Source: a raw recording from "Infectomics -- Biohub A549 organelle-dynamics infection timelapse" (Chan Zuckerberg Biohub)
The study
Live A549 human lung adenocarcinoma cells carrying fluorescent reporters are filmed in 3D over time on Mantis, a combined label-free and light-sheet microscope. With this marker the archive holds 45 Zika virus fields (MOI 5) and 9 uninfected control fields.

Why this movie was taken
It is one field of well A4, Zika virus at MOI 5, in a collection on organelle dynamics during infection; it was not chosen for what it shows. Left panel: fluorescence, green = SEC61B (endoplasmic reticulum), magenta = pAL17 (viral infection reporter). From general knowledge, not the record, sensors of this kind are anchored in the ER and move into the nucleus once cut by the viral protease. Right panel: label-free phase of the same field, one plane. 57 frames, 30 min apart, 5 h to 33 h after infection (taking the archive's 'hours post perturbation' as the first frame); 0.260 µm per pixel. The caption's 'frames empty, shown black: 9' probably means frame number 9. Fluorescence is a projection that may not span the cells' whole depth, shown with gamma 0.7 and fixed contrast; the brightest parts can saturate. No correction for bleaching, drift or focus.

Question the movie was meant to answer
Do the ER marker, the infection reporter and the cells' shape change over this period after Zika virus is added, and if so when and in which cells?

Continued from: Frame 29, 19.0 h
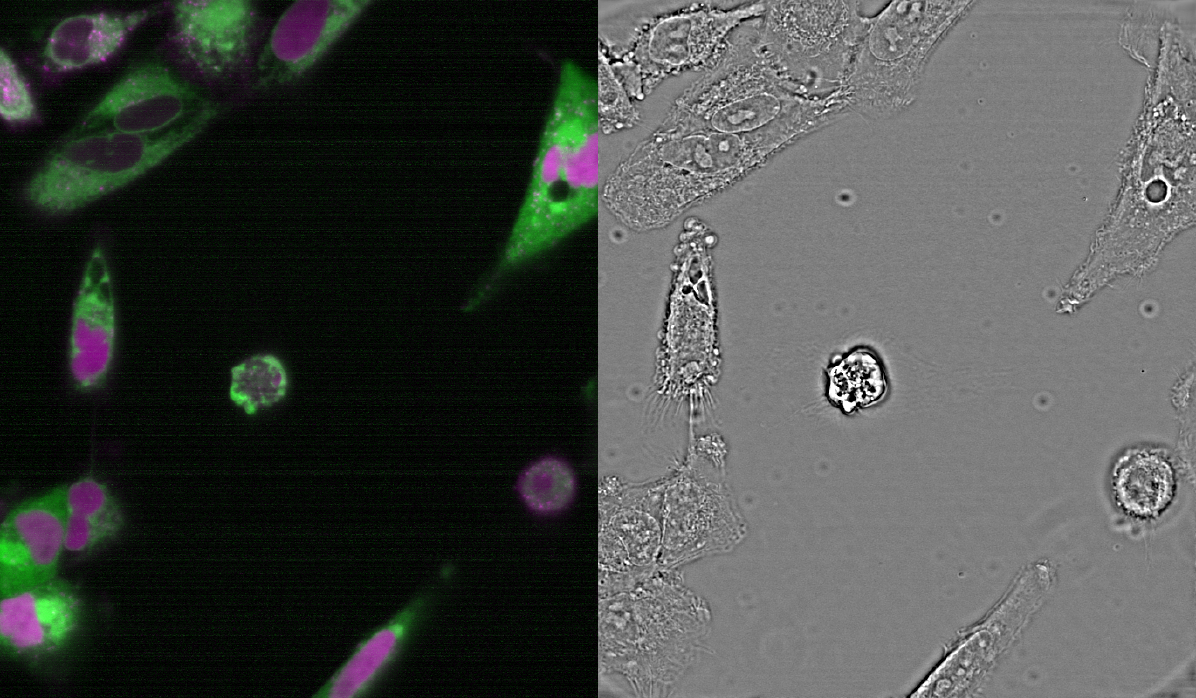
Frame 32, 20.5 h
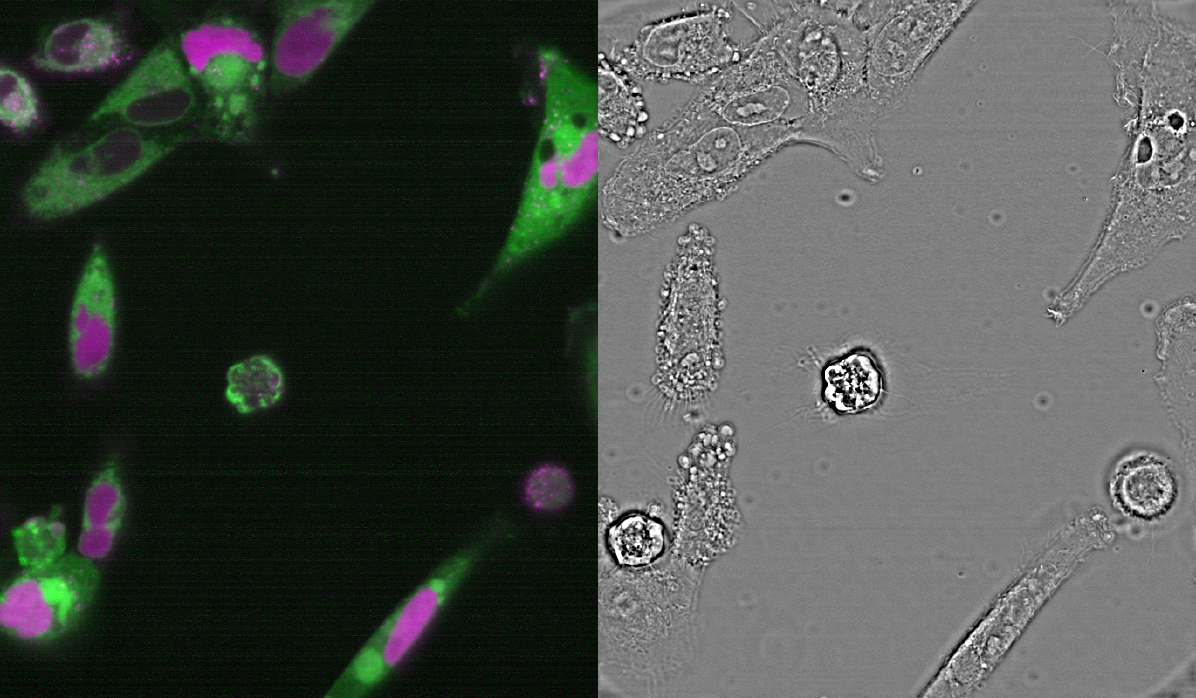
A second cell dies abruptly, and like several neighbours it had carried condensed ER beforehand. At the lower left, the cell beside the bilobed daughter is spread at 19.0 h with a pAL17-filled nucleus and a dense SEC61B cap against it. By 19.5 h its SEC61B is packed into blebs and pAL17 remains only in small round bodies, probably nuclear fragments. It then compacts, like the central cell, which favours apoptosis. Infection is a plausible cause, not a proven one.

The cell below it keeps the dense SEC61B mass it has held since about 16 h, indenting a very bright pAL17 nucleus. The top cell, moving into view from 19.5 h, has an intense pAL17 nucleus bent into a crescent over SEC61B globules, and the spindle cell from the bottom edge has bright SEC61B bodies at its nucleus. Pressing of ER on nuclei matches juxtanuclear Zika replication compartments known from other work, and uninfected fields show neither such masses nor nuclei this bright in pAL17. Overexpressed SEC61B could still aggregate. The binucleate-looking cell's nuclei stay dim.

Vacuoles look reversible: the upper daughter's disappear, and the right-edge cell's vanishes at 19.5 h before others form. The rounded newcomer loses its distinct pAL17 centre by 20.5 h, still undivided.

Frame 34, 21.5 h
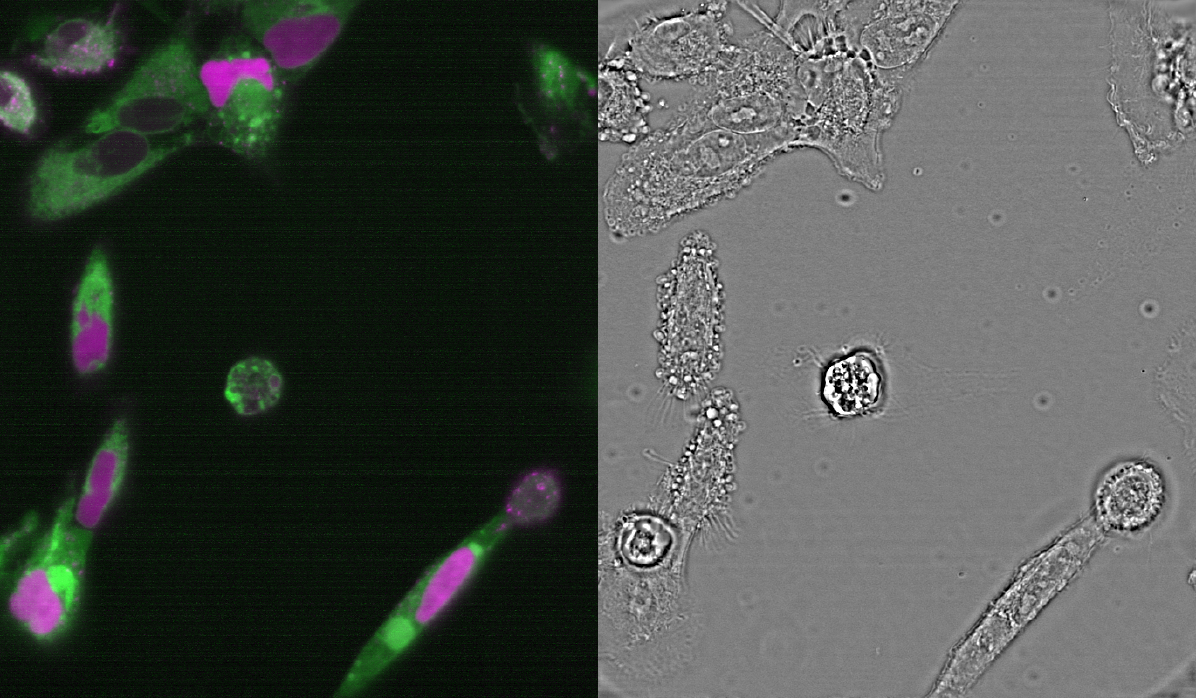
The vacuolated right-edge cell has abruptly given up its spread shape, probably a third collapse. At 21.0 h it is still spread, with a dense SEC61B mass against its bright, lobed pAL17 nucleus and its large vacuoles no longer evident. By 21.5 h it is gone from its footprint, and phase shows a cluster of blebs at the edge. The SEC61B-containing tip beside the blebs, with pAL17 puncta and a ruffling margin, belongs to a neighbour that was already visible above the cell. Blebbing favours death, but the nucleus is out of view. Loss of the vacuoles beforehand argues against simple vacuole swelling to rupture.

The top cell and the lower-left cell keep their juxtanuclear SEC61B masses and deformed pAL17 nuclei, so these are stable structures, strengthening but not proving viral ER remodelling. Beside them, the bilobed daughter's nucleus smooths into a rod as the cell elongates, favouring squeezing over imperfect segregation.

The lower-left corpse stays round in phase but loses its distinct packed SEC61B, perhaps through secondary lysis. The spindle cell from the bottom edge now touches the round newcomer, which holds diffuse pAL17 and puncta but has still not divided. The binucleate-looking cell's nuclei stay dim.

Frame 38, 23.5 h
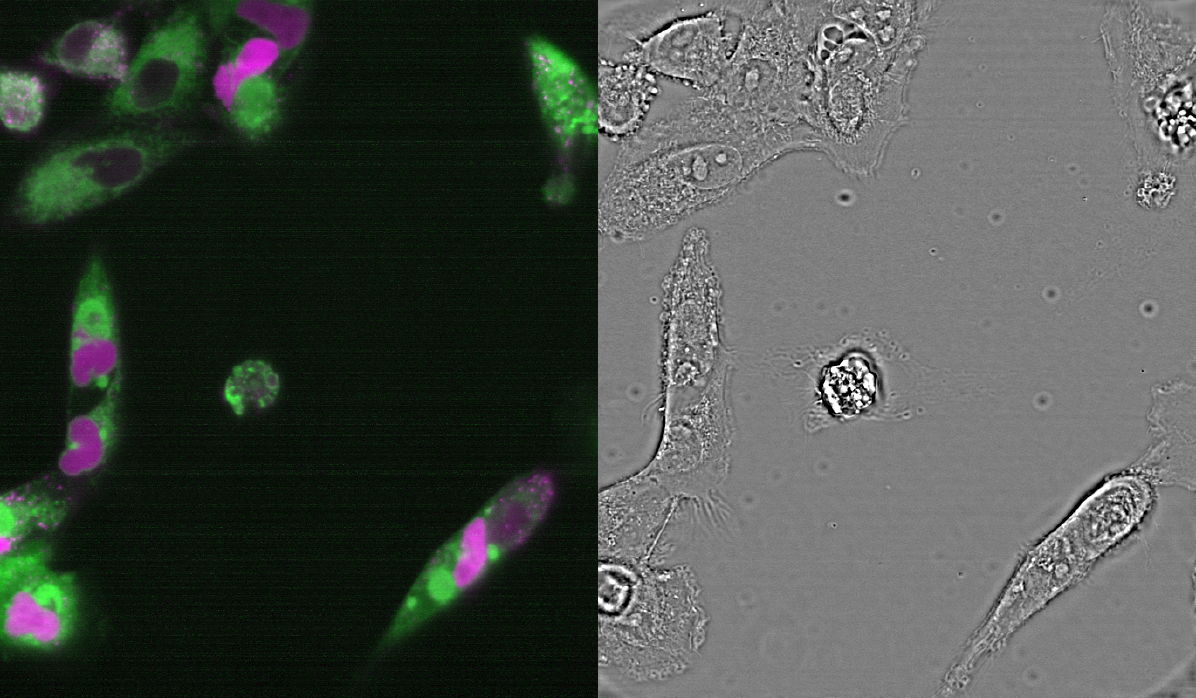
The round newcomer re-spreads without dividing. From 22.0 h it elongates along the spindle cell from the bottom edge, with a single oval nucleus suggested in phase by 23.5 h, but pAL17 stays faint there rather than refilling it as in earlier daughters. Mitotic slippage, or rounding that was never mitosis, could explain this.

Putative viral ER remodelling is spreading or maturing. In the upper daughter, SEC61B gathers from 22.5 h into a ring-like mass against an increasingly indented nucleus; the top cell's globules merge into a compact mass as its pAL17-bright nucleus becomes dumbbell-shaped. The bottom-edge spindle and lower-left cells keep similar masses, and another cell with a very bright pAL17 nucleus and a mass of its own starts to enter from the left edge. SEC61B aggregation remains possible. The sister's nucleus bends again as the two daughters regain contact, so tension also contributes.

At the right edge, the blebbed cluster persists through 23.5 h over the old cell's site, without re-spreading, which supports that cell's death. The SEC61B-filled body with pAL17 puncta beside it is its neighbour, still ruffling. The binucleate-looking cell now separates into two cells, both with dim nuclei.

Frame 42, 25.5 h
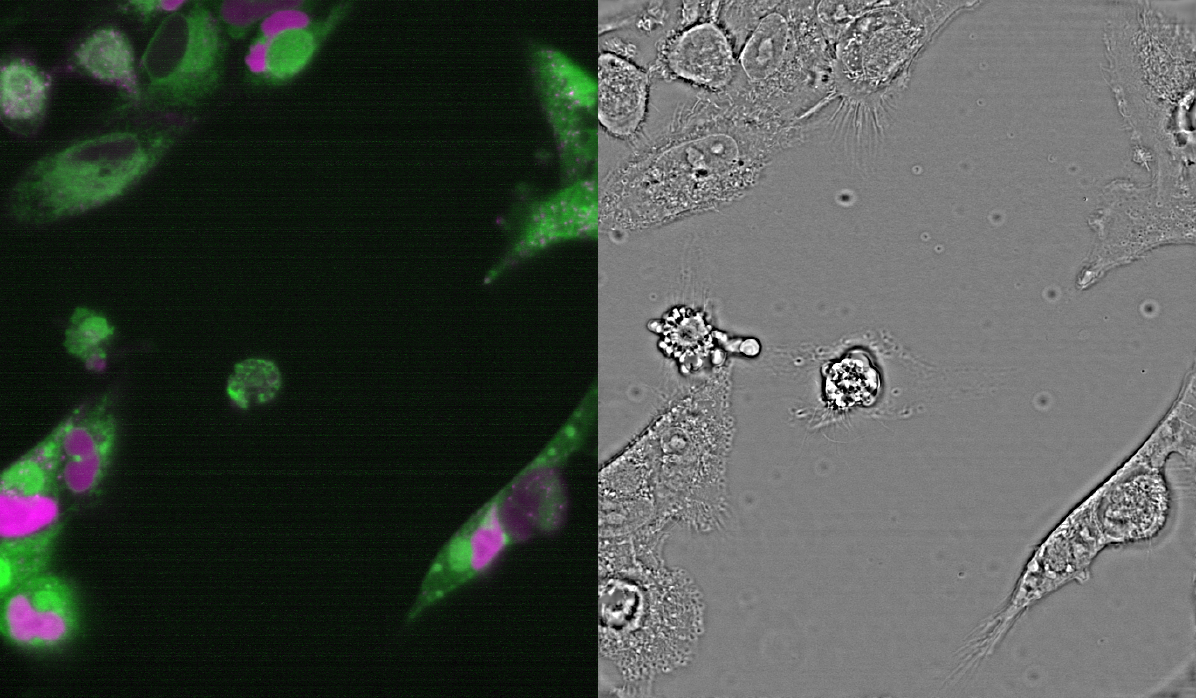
The upper daughter dies, another collapse of a cell that already carried a juxtanuclear SEC61B mass. The ring-like mass and the indented, pAL17-filled nucleus hold steady through 24.5 h. By 25.0 h the cell has contracted, leaving retraction fibres, and its pAL17 is confined to a smaller body. By 25.5 h SEC61B is packed into a blebbed remnant with only a small pAL17 body beside it, so the nucleus has shrunk or failed. Apoptosis is likely. Viral ER stress could be the trigger, but the sister survives, as do the lower-left and top cells with larger masses, so a mass does not mean immediate death.

The top cell's SEC61B mass becomes a larger, rounder body pressed against its bright nucleus. The spindle cell from the bottom edge extends a process past the newcomer, which bulges with faint pAL17.

At the right edge the blebbed cluster has become a smooth round body by 24.0 h. From the same time a new process, tipped by a ruffle and then filling with SEC61B, spreads in below it and joins up with the neighbour above. Its nucleus is out of view, so whether it is a new arrival cannot be settled. The dim-nucleus cells stay dim and reticular.

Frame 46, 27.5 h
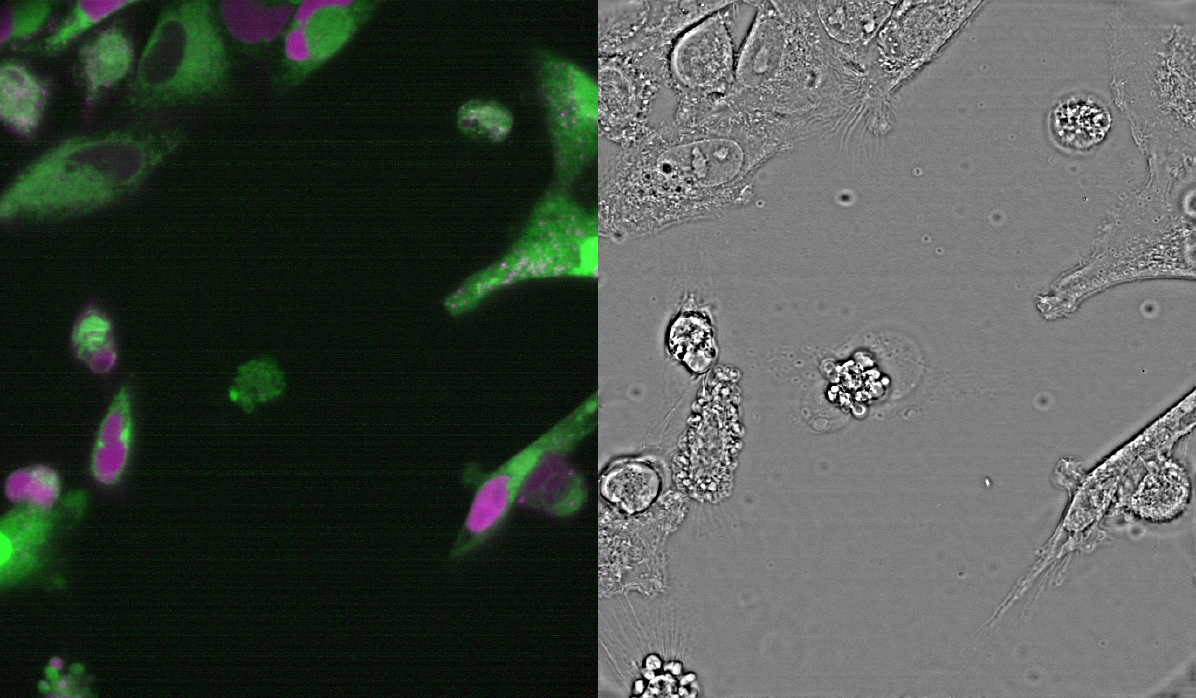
Death now spreads through the cluster of cells with bright pAL17 nuclei and SEC61B masses. The bilobed sister starts retracting at 27.0 h; by 27.5 h it is a narrow, blebbed spindle, but pAL17 still fills its nucleus, so the nuclear barrier holds. Its bright-nucleus neighbour contracts, then rounds with a smaller, dimmer pAL17 body and no distinct SEC61B mass. The lower-left cell goes from spread to a blebbed remnant with retraction fibres within half an hour. Apoptosis is likely for the last two and possibly starting in the sister. The dim-nucleus cells stay spread and reticular, favouring infection-linked death, though contact or local stress could contribute.

The central corpse loses its sharp SEC61B pattern as thin membrane balloons form around it, suggesting secondary lysis. A granular round cell appears near the right edge, probably a detached corpse drifting in. The spindle cell from the bottom edge survives, its nucleus having moved ahead of its SEC61B mass. Against it the newcomer stays rounded with faint nuclear pAL17, its SEC61B gathered into a lobe from 26.0 h. The spread right-edge cell keeps advancing, with very bright SEC61B appearing at the edge of view.

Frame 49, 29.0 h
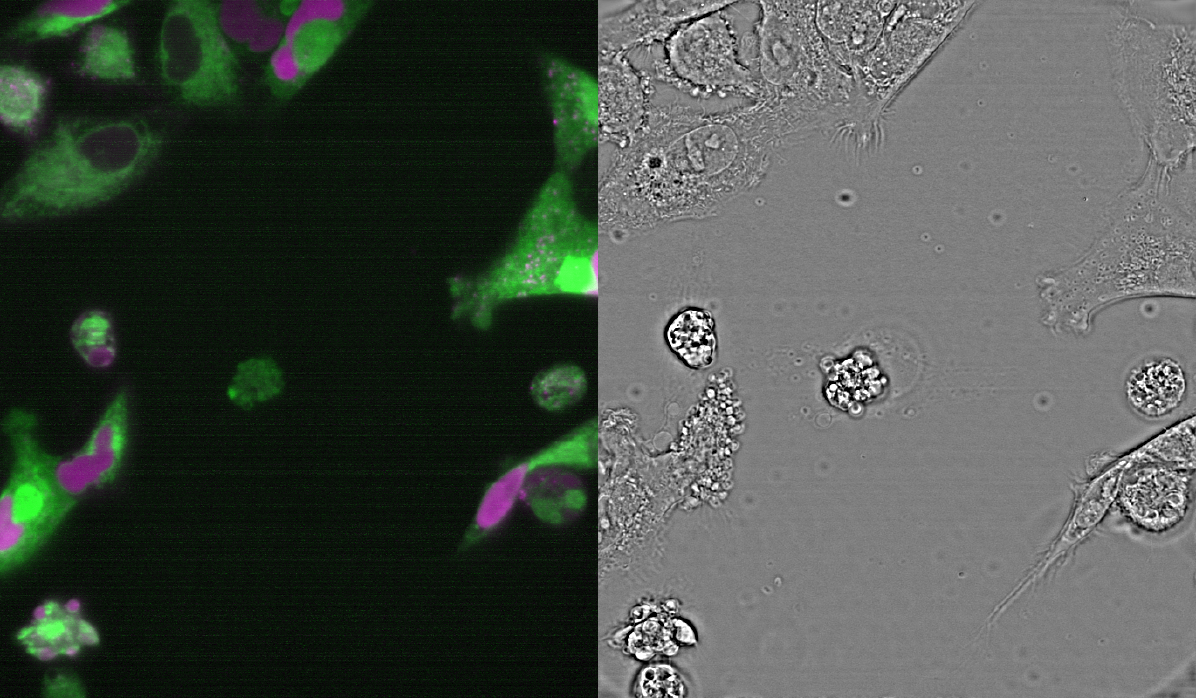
The bilobed sister survives its contraction, so my suggestion at 27.5 h that apoptosis might be starting there now looks wrong. It stays narrow and granular through 28.5 h. By 29.0 h it extends toward an SEC61B-rich cell that has spread in from the left edge, and its nucleus bends and shifts that way, still filled with pAL17. The nuclear barrier therefore holds, and traction or contact with this neighbour probably reshapes the nucleus.

That neighbour and the right-edge cell each reveal a very bright, compact SEC61B mass beside a pAL17-bright nucleus. Both are spread, and the right-edge cell pushes out a ruffled lamella, so putative viral ER remodelling is compatible with motility.

The lower-left corpse shows pAL17 only in small peripheral bodies around packed SEC61B, supporting apoptotic nuclear fragmentation. The rounded cell above the left-edge neighbour dims and leaves view, its fate unclear. The granular round cell moves abruptly by 28.0 h, confirming detachment. The dim-nucleus cells stay reticular.

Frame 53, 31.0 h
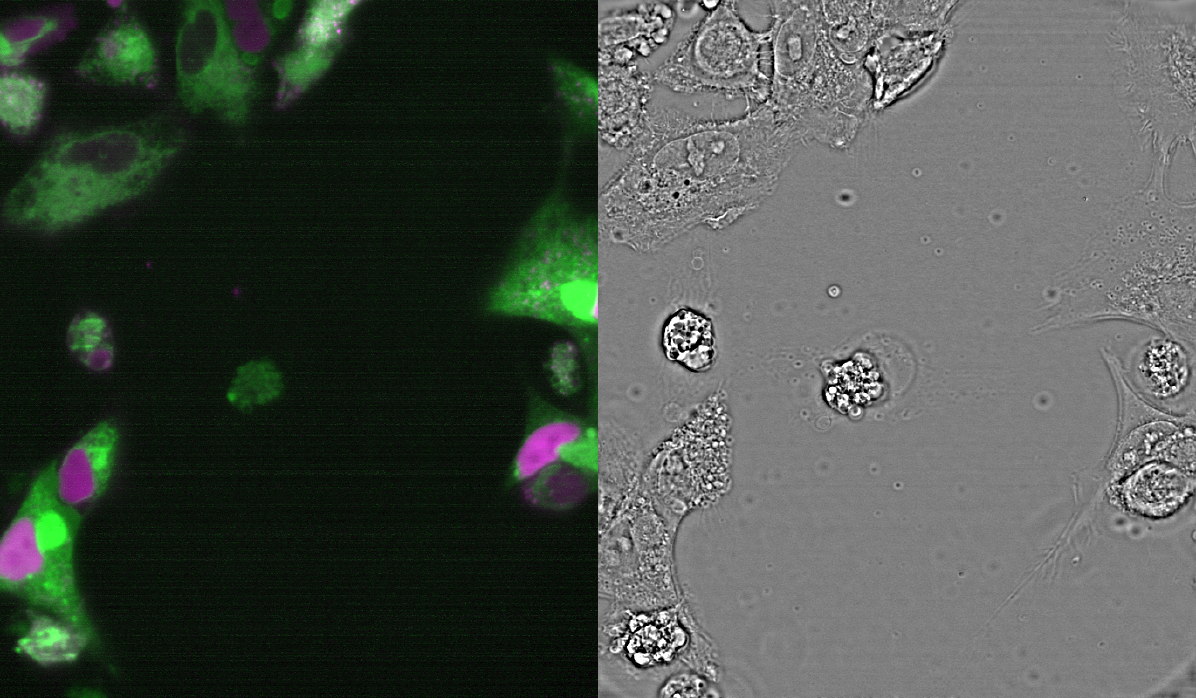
The top cell now dies after carrying its SEC61B mass against a deformed, pAL17-filled nucleus for nearly ten hours. It is spread at 29.5 h, but by 30.0 h it is a cluster of blebs without a distinct pAL17 nucleus, and at 31.0 h a compact, refractile remnant. The nuclear barrier has probably failed during apoptosis, with infection a plausible cause. From 30.5 h another cell, rich in SEC61B and pAL17 puncta, extends in behind the remnant; its signal overlaps the corpse. A granular, blebbed cell in the upper left corner may be following.

The bilobed sister continues to recover: its nucleus rounds into an oval by 30.0 h, still full of pAL17, supporting mechanical deformation over nuclear fragmentation. Its left-edge neighbour extends an SEC61B-filled process to the lower-left corpse while keeping its compact mass, so it stays motile.

The spindle cell from the bottom edge withdraws its long process between 30.0 and 30.5 h, leaving retraction fibres; its nucleus broadens but stays pAL17-bright, so this is retraction, not death. The dim-nucleus cells stay spread and reticular.

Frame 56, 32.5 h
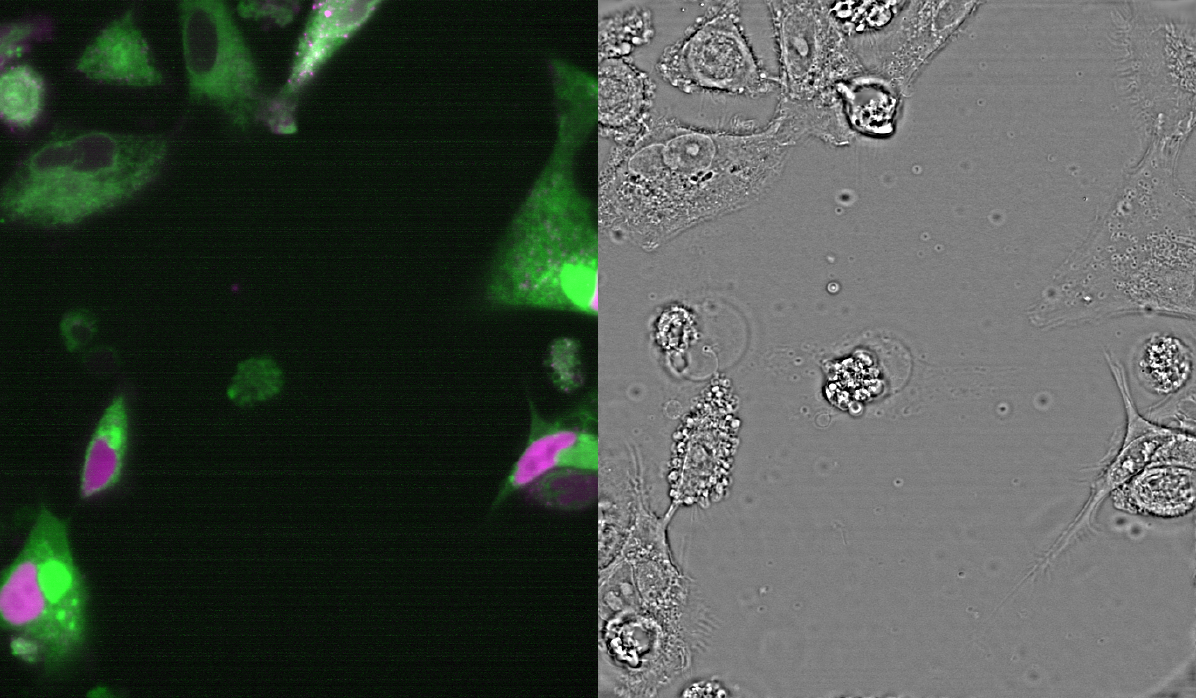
Loss of cell integrity now continues in two stages: fresh collapse at the top, and lysis of an older corpse. A top-edge cell with a pAL17-filled nucleus is spread at 31.0 h but a cluster of blebs by 31.5 h, probably another apoptosis. The upper-left corner cell also loses its distinct nuclear pAL17 by 32.0 h, supporting its suspected death. The corpse above the bilobed sister, probably the upper daughter's, keeps packed SEC61B and a pAL17 body until 31.5 h; by 32.0 h both fade as a membrane balloon swells, suggesting secondary lysis.

The SEC61B-rich spindle cell that came in behind the top cell's remains is now spread and alive, beside the compact refractile body that the top cell probably left.

The bilobed sister separates from its left-edge neighbour except for a thin strand and becomes narrow and blebbed. Its nucleus holds pAL17, and it survived a similar contraction, so death is uncertain. That neighbour and the right-edge cell keep remodelling their edges despite large SEC61B masses. The dim-nucleus cells remain spread and reticular.

